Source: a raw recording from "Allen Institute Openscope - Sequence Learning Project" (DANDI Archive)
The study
Head-fixed mice on a running wheel passively watch three 2 s natural movie clips (A, B, C) while two-photon microscopy images four visual cortical areas at two depths each. Random-order sessions come before and after training with the fixed order A-B-C. The project asks whether cortical neurons come to predict a learned sequence, and whether this is common to several areas.

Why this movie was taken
It is one of many recordings, not chosen for what it shows. Awake male mouse 680787 (103 days, Cux2-CreERT2;Camk2a-tTA;Ai93), with three earlier training sessions, 22 min into a random-order session. Upper-layer excitatory neurons express GCaMP6f, which brightens when a cell fires. Posteromedial visual cortex (PM), one plane 257 µm deep. Left: fluorescence, fixed contrast. Right: dF/F against each pixel's median in this clip, 0 (black) to +42% (white); flickering speckle is noise. 142 frames over 59.26 s, about 0.42 s apart, each averaging 4 raw frames; smoothed, motion-corrected by the authors; 1.2 µm pixels. Stimuli change every 2 s from 0.8 s (B already on at 0 s); grey screen at 8.8, 40.8 and 58.8 s, C at 14.8, 24.8, 34.8 and 56.8 s, otherwise A or B. Recorded running speed is 0 throughout. Averaging blurs fast events; cells active most of the clip look weak in dF/F.

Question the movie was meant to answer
Which cells in this plane change brightness, when, and is there any relation to the clips or grey screen?

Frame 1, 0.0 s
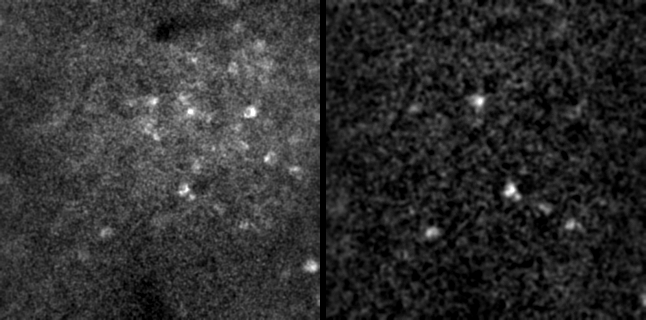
Layer 2/3 pyramidal neurons of area PM, a higher visual area that receives much of its drive from primary visual cortex, are being sampled in one thin optical plane. When such a cell spikes, calcium enters through voltage-gated channels and binds GCaMP6f, which brightens within tens of milliseconds and decays over several hundred, so each bright soma reports recent firing rather than single spikes. The recording asks whether these cells follow the clips, their changes, or the grey screen; with clips in random order, a cell trained on A-B-C cannot reliably predict what comes next.

Clip B is on and the mouse is still. Activity is sparse: about five somata stand clearly above their own medians, the strongest being a central cell with a smaller bright spot against it, perhaps a neighbour or a process, and another cell roughly 110 µm away. They probably fired within the last second or so, but one frame cannot tie them to B. Several neurons that are bright in raw fluorescence, including the brightest ring-shaped soma, show almost no dF/F, so they are near their usual level, through high expression, resting calcium or sustained firing. Most labelled cells are quiet or too dim to resolve, and the dark gaps are probably vessels or their shadows.

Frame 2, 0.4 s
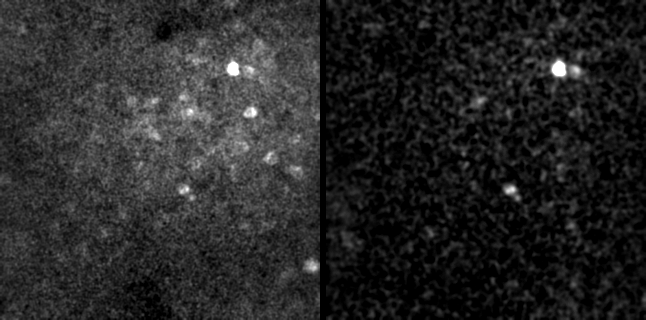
One neuron has just fired strongly, probably a burst of several spikes. Its soma was barely above the surrounding tissue in the last frame and now exceeds the top of the dF/F scale, so calcium entered within about 0.4 s. A dimmer soma roughly 20 µm away rises in the same frame. The two may share input, but some of the second signal could be out-of-focus light from the first.

Clip B has been on for well over a second and does not change until 0.8 s, so this is not a response to a clip change. A particular late scene in B could have driven it, as could spontaneous activity; later B showings can separate these.

Meanwhile the cells active at 0.0 s are falling silent. The upper one has lost most of its signal and the lower ones are nearly back to baseline, about as fast as GCaMP6f decays once spiking stops. The central cell fades less, perhaps because it is still firing a little.

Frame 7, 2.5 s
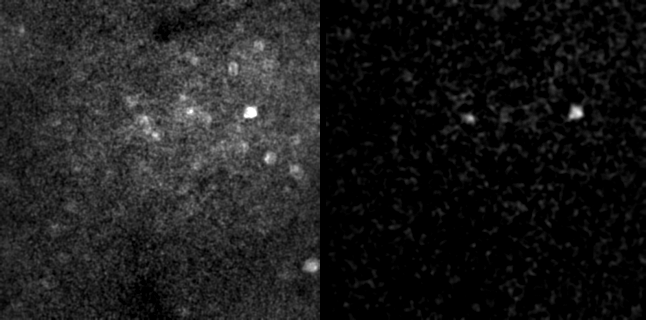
The PM neurons are firing in turn rather than as a group. The strongly bursting cell stays above the dF/F scale at 0.8 s, fades by 1.3 s and is almost at baseline by 1.7 s, so its spiking probably ended around the clip change. At rest it again looks ring-shaped, because GCaMP6f is largely excluded from the nucleus. Its dim neighbour goes dark while it is still saturated, so that signal was probably a separate cell or process rather than out-of-focus light.

The clip that began at 0.8 s is another showing of B, and its start triggers no broad onset response: only a few dim spots in the upper field, mostly near the bursting cell, are up at 1.3 s. The burster does not refire near 2.4 s, the point in this showing that matches its burst, which weakens a late-scene explanation. The central soma and its adjacent spot, silent by 0.8 s, fire again together at 1.7 s, which fits either one cell with its process or two coupled neighbours; they have now been active about 0.9–1.2 s into B twice. By 2.5 s a cell with steadily bright raw fluorescence has fired, so its high baseline did not mean a saturated indicator. Such staggered firing could reflect different scenes in B or spontaneous activity; two showings cannot tell.

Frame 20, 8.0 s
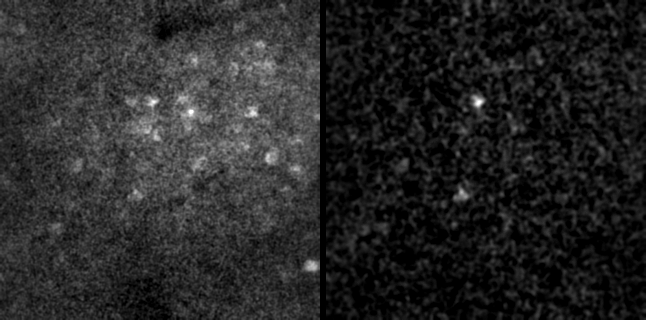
The PM neurons keep firing in small, changing subsets, with a lull in the middle. The cell that was bright at 2.5 s is back near baseline by 3.4 s, when the ring-shaped burster of 0.4 s fires again, more weakly, and by 4.2 s no soma stands clearly above its median. Activity returns during clip A, which began at 4.8 s: one soma at the field's edge at 5.0 s, then about four to seven scattered cells from 5.5 to 6.3 s, two of them in the lower field staying up for about a second. At 6.7 s, just before the change back to B, a mid-field soma fires the strongest event of this stretch and fades quickly. By 8.0 s, late in B, the upper cell that was active at 0.0 s and a new lower cell lead.

Sparse, selective firing to particular scenes would look like this, but so would spontaneous activity. The burster's last rise, strongest at 7.1 s, is already under way at 6.7 s, before the change, so its repeats are not locked to clip onsets. The upper cell was up 1.2 s into B at both 0.0 and 8.0 s, but not at that point in the two B showings between, so any scene preference is unreliable.

Diffuse fluorescence between somata is lowest around 4.2 s and higher at 7.1–8.0 s. Neuropil activity could do this, as could a small focal shift or blood-volume change. Grey screen has not yet begun.

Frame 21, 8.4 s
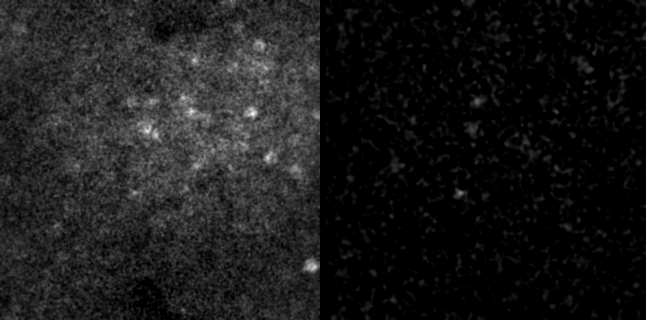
The two neurons that led at 8.0 s are now decaying, with no comparably strong cell taking over. The upper one loses most of its dF/F in about 0.4 s, as expected if its spiking stopped and calcium was cleared. The lower one, weaker to begin with, keeps more of its signal, so it may have fired later or still be firing a little. A soma just below the upper cell, steadily bright in raw fluorescence, rises only faintly, too little to call an event.

The tissue between somata also darkens across the field, reversing the 7.1–8.0 s rise. Falling neuropil activity could do this, but so abrupt and widespread a drop also fits a slight focal shift, which could exaggerate the somatic declines.

The clip is still on: grey screen starts at 8.8 s, so losing the movie cannot explain this quieting. Any drop after 8.8 s must be judged against a decline already under way.

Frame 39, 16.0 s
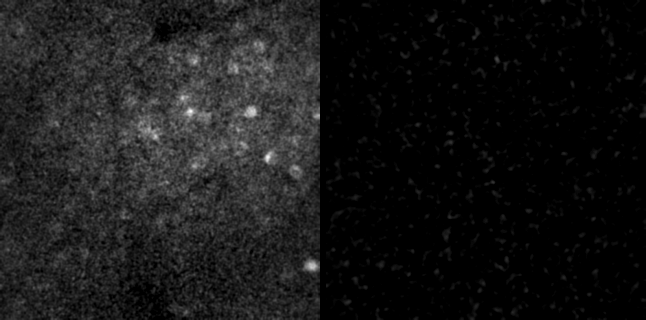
The PM neurons go nearly silent during grey screen, recover only sparsely afterwards, and are quiet again 1.2 s into C. At 9.7 s no soma stands clearly above its median, and the cell still lit at 8.4 s has decayed. Losing the movie may prolong this quiet, but the decline began earlier, and 16.0 s looks just as quiet with a clip on.

Clip B returns at 10.8 s and brings no visible response by 10.9 s, too soon to judge. By 12.2 s one soma has clearly fired: the lower cell that led at 8.0 s. Both signals come about 1.2–1.4 s into B, so a preferred scene is possible, but the cell stays silent at the same point of the B that starts at 12.8 s and did not rise in the first showings of B, so any drive is unreliable. Only weak spots follow at 13.4 and 14.7 s.

Diffuse signal jumps up and down together across the whole field, brighter at 12.2 and 14.7 s and dimmer between them and at 16.0 s. Steps of a few percent within 0.4 s are too fast and uniform to read as a slow change in the cortex; brief tissue movement or neuropil activity could each contribute.

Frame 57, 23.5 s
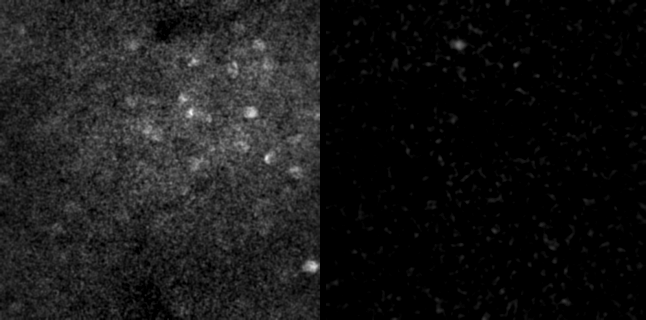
The PM population stays sparse, with a short run of isolated firing around clip A and then a long quiet through two showings of B. The mid-field soma that fired at 6.7 s rises again at 16.4–16.8 s, late in C; its earlier event came late in A, so it is not tied to one clip's scene. An upper soma, weak at 17.2 s, is strong by 17.7 s, 0.9 s into A. At 18.1 s two cells at opposite sides of the field are bright together, one of them beside the steadily bright edge neuron; that one is already fading at 18.5 s, late in A, and near baseline by 19.8 s, as expected after a brief burst. From 19.8 to 22.3 s nothing more than a weak soma at 21.4 s stands out, and at 23.5 s one upper neuron, hardly visible in raw fluorescence at 16.0 s, has fired modestly, 0.7 s into A. With so few repeats, scene preference and spontaneous firing remain indistinguishable.

Diffuse signal flickers across the whole field from frame to frame with no matching change in somata and no relation to the 2 s clips, which again suggests small movements or field-wide neuropil fluctuation rather than a slow swing. Such quiet while clips play further weakens the idea that grey screen caused the earlier silence.

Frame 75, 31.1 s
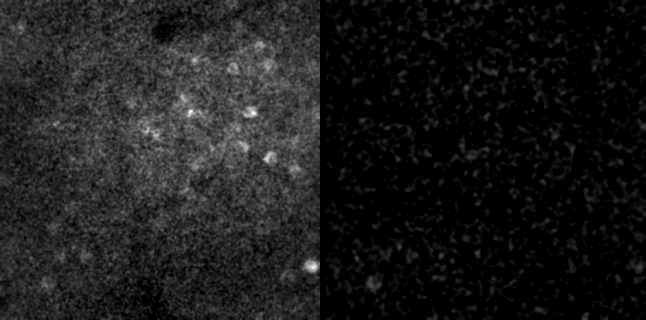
Firing in PM becomes slightly more frequent but stays staggered, with a new neuron or pair active at most moments. At 24.8 s an upper soma and a distant lower one are bright just as C begins, so their spikes probably belong to the preceding A. By 26.1 s, 1.3 s into C, no soma stands out, much as at 16.0 s, giving no sign of a population response to that part of C. A lower neuron then fires at 27.3 s.

The upper soma rises again at 27.7 s, 0.9 s into A, together with the mid-field soma that fired at 6.7 and 16.4 s, and once more, weakly, at 28.6 s. Its events therefore fall at different points of A, which argues against a preference for one late scene.

The two strongest events follow each other in the next A. A cell dim at 28.6 s fires a presumably multi-spike burst at 29.8 s, 1.0 s into the clip. As it fades at 30.3 s, the ring-shaped cell that burst at 0.4 s fires strongly again, with weaker rises in three other cells toward the same side of the field. It burst late in B before and late in A now, so it is not driven by one scene of one clip. All are near baseline by 31.1 s, when a soma nearer the lower edge is faintly up.

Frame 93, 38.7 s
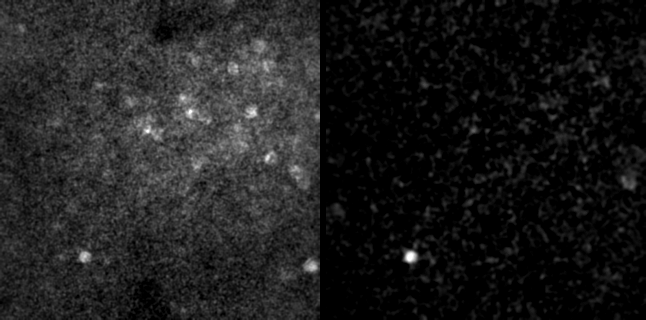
PM stays sparse over these clips, firing one or two cells at a time, until one lower neuron fires a strong, probably multi-spike burst. The faint soma seen at 31.1 s fades and no soma stands out at 32.4 s. The mid-field soma then fires strongly at 32.8 s, around a change from A to A, and the upper cell last seen at 8.0 s follows at 33.2 s, 0.4 s into A, although its earlier events came late in B. A lower-central cell fires at 33.6 s and much more strongly at 34.5 s, 1.7 s into the same A, so its weak signal at 34.9 s, just after C begins, is probably calcium left from that second event.

One lower soma is up at 35.3 s, 0.5 s into C, but at 36.1 s, 1.3 s into C, the population is near-silent, as it was at about this point in the two earlier C showings. A consistently weak drive from those scenes is possible, but similar lulls occur in other clips, as at 32.4 s.

A weak upper patch at 37.4 s is too diffuse to assign to one cell, and the mid-field soma fires again at 38.2 s, 1.4 s into B; it has now fired in A, B and C. The burst at 38.7 s comes from the lower soma of 35.3 s and precedes or straddles the 38.8 s change, so it reflects a late scene in B or spontaneous firing. A soma near the opposite edge rises weakly with it, about 280 µm away, too far for optical spill-over.

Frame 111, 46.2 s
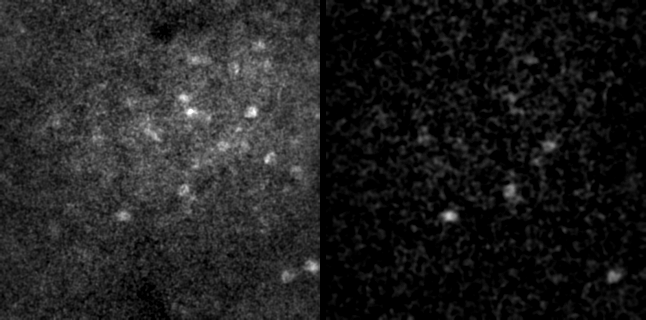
PM falls quiet again during this second grey screen, apart from one cell that had fired as it began. The 38.7 s burst is gone by 39.9 s, when the steadily bright neuron near the edge brightens modestly beside the weak soma seen at 38.7 s; the mid-field soma follows at 40.3 s, late in B. A lower-central neuron at baseline then is at its brightest in the frame that straddles the switch to grey at 40.8 s and is already decaying at 41.2 s, so its spikes probably date from B's last moments rather than from a response to grey. Nothing new stands out until upper neurons fire weakly at 42.4 s, late in grey. Two quiet grey screens could mean that PM is driven less without a movie, but equally long lulls occur while clips play, so chance is not excluded.

Three showings of B follow. The 38.7 s cell rises at 43.7 s, 0.9 s into the first, with two weaker cells, and a ring-shaped neuron near the edge fires briefly at 44.6 s. The lower-central neuron is active again at 45.0 s and strongest at about 45.8 s, 1.0 s into the next B, so it is not grey-specific. Two other cells up at 45.0 s, only 0.2 s after a change, probably began firing in the previous clip, and a soma near the centre is bright at 45.4–45.8 s. At 46.2 s about four scattered somata are active, including a ring-shaped one: modest overlap, which could be shared drive or chance.

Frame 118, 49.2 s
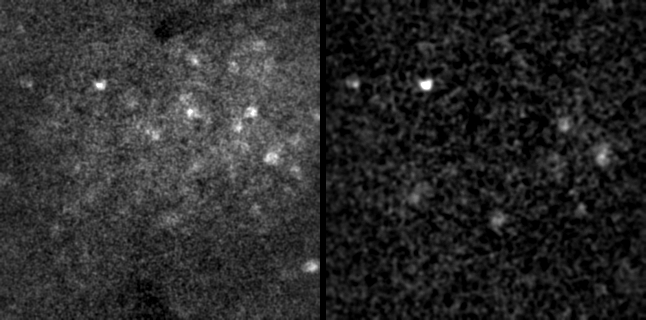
Three PM neurons now stay active through much of one clip, the clearest overlap with a clip so far. The 46.2 s cells are nearly back to baseline by 46.7 s, before the change to another showing of B at 46.8 s. At 47.1 s, 0.3 s into B, a neuron near the upper field edge and a lower one about 240 µm away begin to rise, with a hint of both already at 46.7 s. Both are strong from 47.5 to 48.8 s, longer than one brief burst would probably last, so they likely kept spiking. A third, beside a steadily bright soma, fluctuates at a lower level.

The first two have faded by 49.2 s, 0.4 s into A, and the lower one was already weakening by 48.8 s. Their timing fits the clip, but B was shown a dozen times earlier in this recording without either cell firing clearly, so B's scenes alone cannot explain them; spontaneous co-activity or a change in brain state is needed too.

At 49.2 s another upper neuron, silent at 48.8 s, exceeds the scale: a probable multi-spike burst, possibly triggered by the start of A. A ring-shaped soma, faintly up at 48.8 s, also strengthens, so its rise may predate the change.

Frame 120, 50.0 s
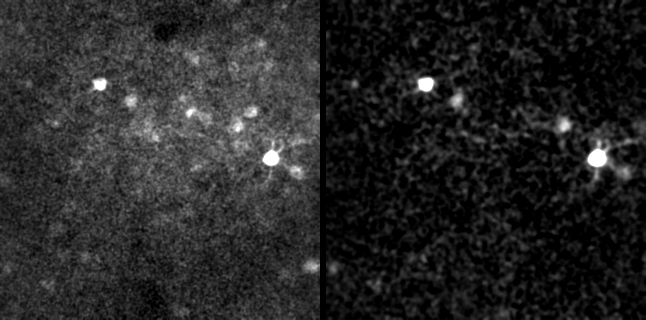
The ring-shaped PM neuron now fires the strongest burst seen so far. Only modestly active at 49.2 and 49.6 s, its soma far exceeds the scale by 50.0 s, and several short processes light up around it, one already faintly visible at 49.6 s. These are probably proximal dendrites lying in the plane: in pyramidal cells, spikes travel back into dendrites and open calcium channels there. A labelled neighbour also brightens weakly, but glow or a dendrite from the burst could contribute.

The upper neuron that burst at 49.2 s dims at 49.6 s and exceeds the scale again at 50.0 s, so it fired at least twice within this clip. A third soma peaks at 49.6 s and is decaying, while a fourth, beside the upper neuron, has just risen. The weaker lower cells have gone silent.

The clip is A, 1.2 s old. Staggered peaks fit different scene preferences, but A has been shown seven times before in this recording without the upper neuron firing, and the ring-shaped one rose only weakly, once, about 1.5 s into A. If A drives them, something else must have raised their responsiveness; chance co-activity also remains possible.

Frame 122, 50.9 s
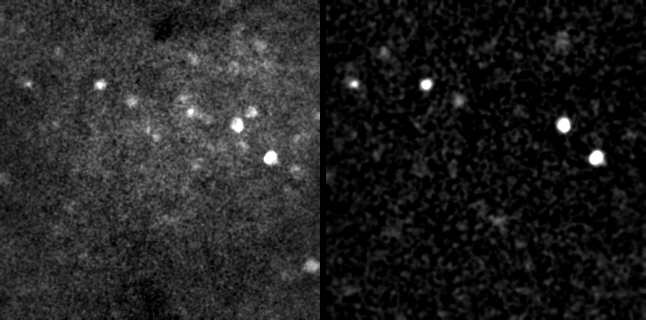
A third PM neuron, about 55 µm from the ring-shaped cell, now fires a strong, probably multi-spike burst. It was fading at 50.0 s but exceeds the dF/F scale by 50.4 s, so that dip separated two firing episodes. Its new spikes belong to the same showing of A, bringing three strongly active somata into one clip. Shared or successive scene drive could explain this, as could spontaneous co-activity.

The ring-shaped neuron is past its peak. Its processes are fainter at 50.4 s and lost by 50.9 s while its soma stays above scale, probably because thin dendrites clear calcium faster, though their weaker signal also sinks into noise sooner. Its neighbour loses its dF/F by 50.4 s, so simple glow from the burst is unlikely. The upper neuron decays slowly, perhaps with some continued firing.

The neuron near the upper field edge that was active through the last B lights up again at 50.9 s, and a second upper soma rises weakly with it. The clip, again A, changed only 0.1 s earlier, so their spikes most likely began in the previous showing.

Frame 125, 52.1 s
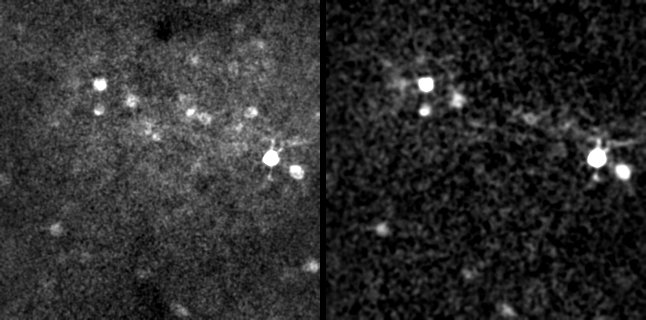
Several PM neurons now fire almost together, the broadest co-activity so far, after a second in which the earlier bursts died away. The third burster and the upper neuron fade steadily through 51.7 s, and the ring-shaped cell more slowly, so most of their spiking had probably ended. At 51.3 s a cell at the field's edge rises briefly. A central neuron beside a steadily bright soma then fires alone at 51.7 s and has lost more than half its signal by 52.1 s.

By 52.1 s the ring-shaped neuron has burst again, its proximal processes relit, and its neighbour about 35 µm away exceeds the scale as a separate soma, so it is an active cell in its own right. The upper neuron refires too, with two cells near it, weaker lower somata and diffuse neuropil signal.

The ring-shaped and upper neurons were also up together 1.2 s into the previous clip; this one is 1.3 s old, and both are showings of A. A repeated scene could therefore explain the match. But the earlier A showings did not recruit this group, so such drive would have to depend on brain state; shared input or a spontaneous population event remains possible.

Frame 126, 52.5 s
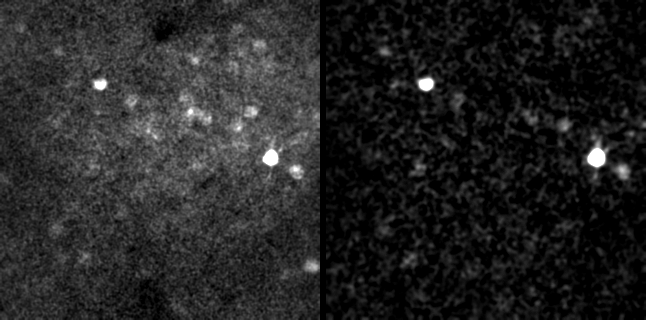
The brief co-activity in PM ends almost as abruptly as it began, leaving only the ring-shaped and upper neurons above the dF/F scale. Those two had the strongest signals, so they may simply have more calcium left to clear, or may still be spiking; saturation hides which. The ring-shaped cell's processes are already fainter, again ahead of its soma, so its second burst has probably passed its peak.

The ring-shaped cell's neighbour drops from above scale to a modest signal, the soma below the upper neuron is lost, the one beside it fades to a faint ring, and the lower somata return to near baseline. This fits a short shared episode whose spiking stopped. Steadily bright cells keep nearly all their contrast over the same 0.4 s, so a focal shift cannot account for losses this large. As this group fades, two other cells begin to rise weakly, one upper and one lower-left, so activity is passing on rather than simply stopping.

The clip, A, is 1.7 s old and does not change until 52.8 s, so its end did not stop the firing. A passing scene or a spontaneous event could each be this brief.

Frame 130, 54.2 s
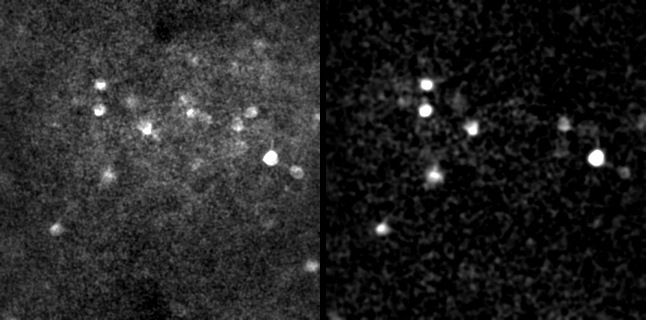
Another burst of co-activity now recruits partly different PM neurons, after a different group has filled the gap. From 52.5 to 53.8 s the upper neuron decays steadily. Meanwhile an upper and a lower-left soma peak at 53.0 s, 0.2 s into a third successive showing of A, with an upper cell on the far side, and a cell at the field's edge follows, above scale at 53.4 s and fading by 54.2 s. The upper neuron then rises above the dF/F scale again at 54.2 s, so it has fired anew. The soma about 30 µm below it began earlier, at 53.4 s, and was strong by 53.8 s. Two further neurons, faint or unresolved at 53.8 s, are bright at 54.2 s along with the mid-field one, so most recruitment falls within about 0.4 s.

The ring-shaped neuron stays above scale, its processes mostly lost by 53.0 s; saturation hides any renewed firing, and its neighbour has nearly gone silent.

The upper neuron has now risen 1.2–1.4 s into three consecutive showings of A. Drive by a scene in A could explain this, but the seven A showings before this run left it silent, so the drive cannot be reliable on its own. A spontaneous rhythm near 2 s fits too.

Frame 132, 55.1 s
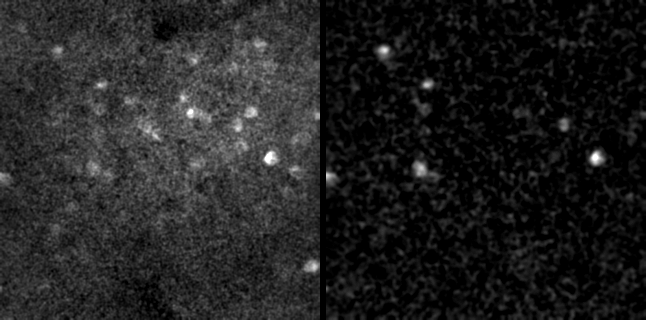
The co-active PM episode collapses before its clip ends, and a second group takes over at the same point as in the previous clip. The mid-field soma bright at 54.2 s is nearly lost by 54.6 s, and the cell below the upper neuron and two lower ones have dropped sharply, so the 54.8 s change cannot have stopped them. Steadily bright cells barely change, so these losses are real. The upper neuron stays above scale at 54.6 s, then decays.

The ring-shaped neuron is finally fading at 55.1 s. A thin process was visible above its soma at 54.2 s and gone by 54.6 s, so it probably did fire again during that episode.

An upper soma and a lower-left cell about 20 µm from one of the fading lower ones rise at 54.6 s and strengthen by 55.1 s. Both did the same at 52.5–53.0 s, after the previous episode, so the order in which cells fire is being repeated from one showing of A to the next. A soma at the field's edge brightens at 55.1 s, 0.3 s into the new A; it also rose at about 51.3 and 53.0–53.4 s, each within 0.6 s of a change. That could be an onset response, or the next step in an internally generated sequence.

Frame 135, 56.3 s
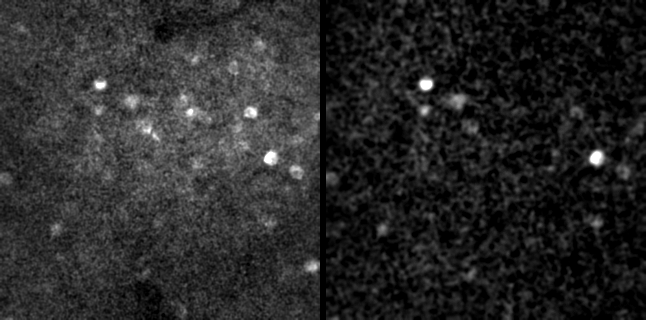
The upper and ring-shaped PM neurons fire together again after a brief lull, 1.5 s into this fourth consecutive showing of A. At 55.5 s the upper neuron is nearly at baseline, while the soma about 30 µm below it fires briefly. The cell at the field's edge is already fading and mostly gone by 55.9 s. The upper neuron begins to rise at 55.9 s and exceeds the scale by 56.3 s; the ring-shaped one climbs from a partial decay, so both have new spikes. A cell beside the upper neuron, the soma below it and the ring-shaped cell's neighbour join more weakly.

The upper neuron has now risen in four consecutive showings of A, about 2.1 s apart. That strengthens the case for recurrence, but because the same clip repeats every 2 s, a preferred scene and a spontaneous rhythm near 2 s predict almost the same thing. A scene in A must also explain why seven earlier showings of A, four of them back to back, left this neuron silent. C, due at 56.8 s, offers a test.

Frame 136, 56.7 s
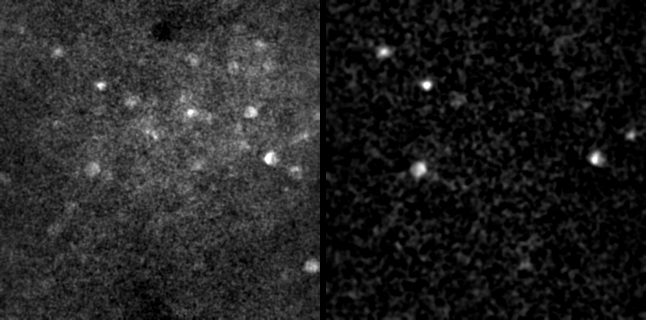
Firing in PM passes from one small group of neurons to another as the clip ends, in the same order as before. Two somata about 150 µm apart, neither standing out at 56.3 s, are now bright: one about 65 µm from the upper neuron, the other about 100 µm from it, so neither is its glow. These are the upper and lower-left cells that also followed the episodes of 52.1 and 54.2 s. A small spot roughly 50 µm from the ring-shaped neuron brightens too, as it did at 54.6 s. It may be an active dendrite whose soma lies outside the plane, or a small part of a cell.

The 56.3 s group is meanwhile fading. The upper and ring-shaped neurons have shrinking signals, as expected if spiking stopped and calcium is being cleared. The soma below the upper neuron and the weak lower cells are lost, and the ring-shaped cell's neighbour has faded.

C begins only at 56.8 s, so the new spikes probably belong to A. That makes three handovers at the end of three showings of A: a recurring sequence, whether paced by the clip or generated within the network. The test in C is still to come.

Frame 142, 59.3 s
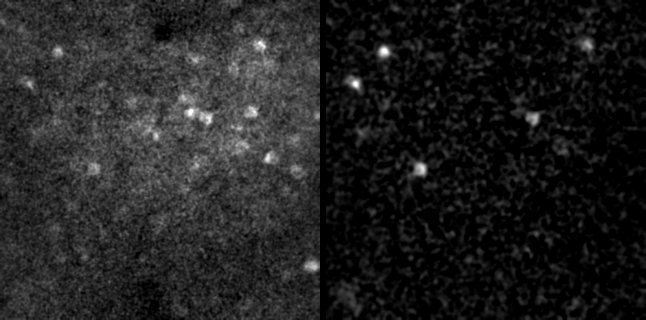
The upper PM neuron fails the test in C: it is lost by 57.6 s and does not rise 1.2–1.6 s into the clip, breaking its run of four. That weakens a fixed 2 s rhythm or general clip timing for this cell. A scene in A remains possible if the cells respond to it only in some states, but so does a spontaneous run that ended. The ring-shaped neuron also falls silent, apart from a brief weak rise near 58.8 s, and only scattered cells are active during C: the clearest, about 55 µm from the upper neuron, bursts at 58.4 s and is fading by 58.8 s. The lower-left soma bright at 56.7 s decays over about 2 s, so it probably kept spiking weakly.

At 59.3 s, about 0.5 s into grey, that soma refires, two upper-left cells become strongly bright, and a central and a far upper-right soma join. Most rose since 58.8 s, so losing the movie may have triggered them. However, three were active before grey, and the lower-left soma and one upper-left cell had already peaked near 53.0, 55.1 and 56.7 s, so their return roughly continues a recurrence of about 2 s that spanned A, C and grey. The two earlier grey screens were nearly silent. PM firing here is sparse and staggered, with no proven link to the clips or grey.

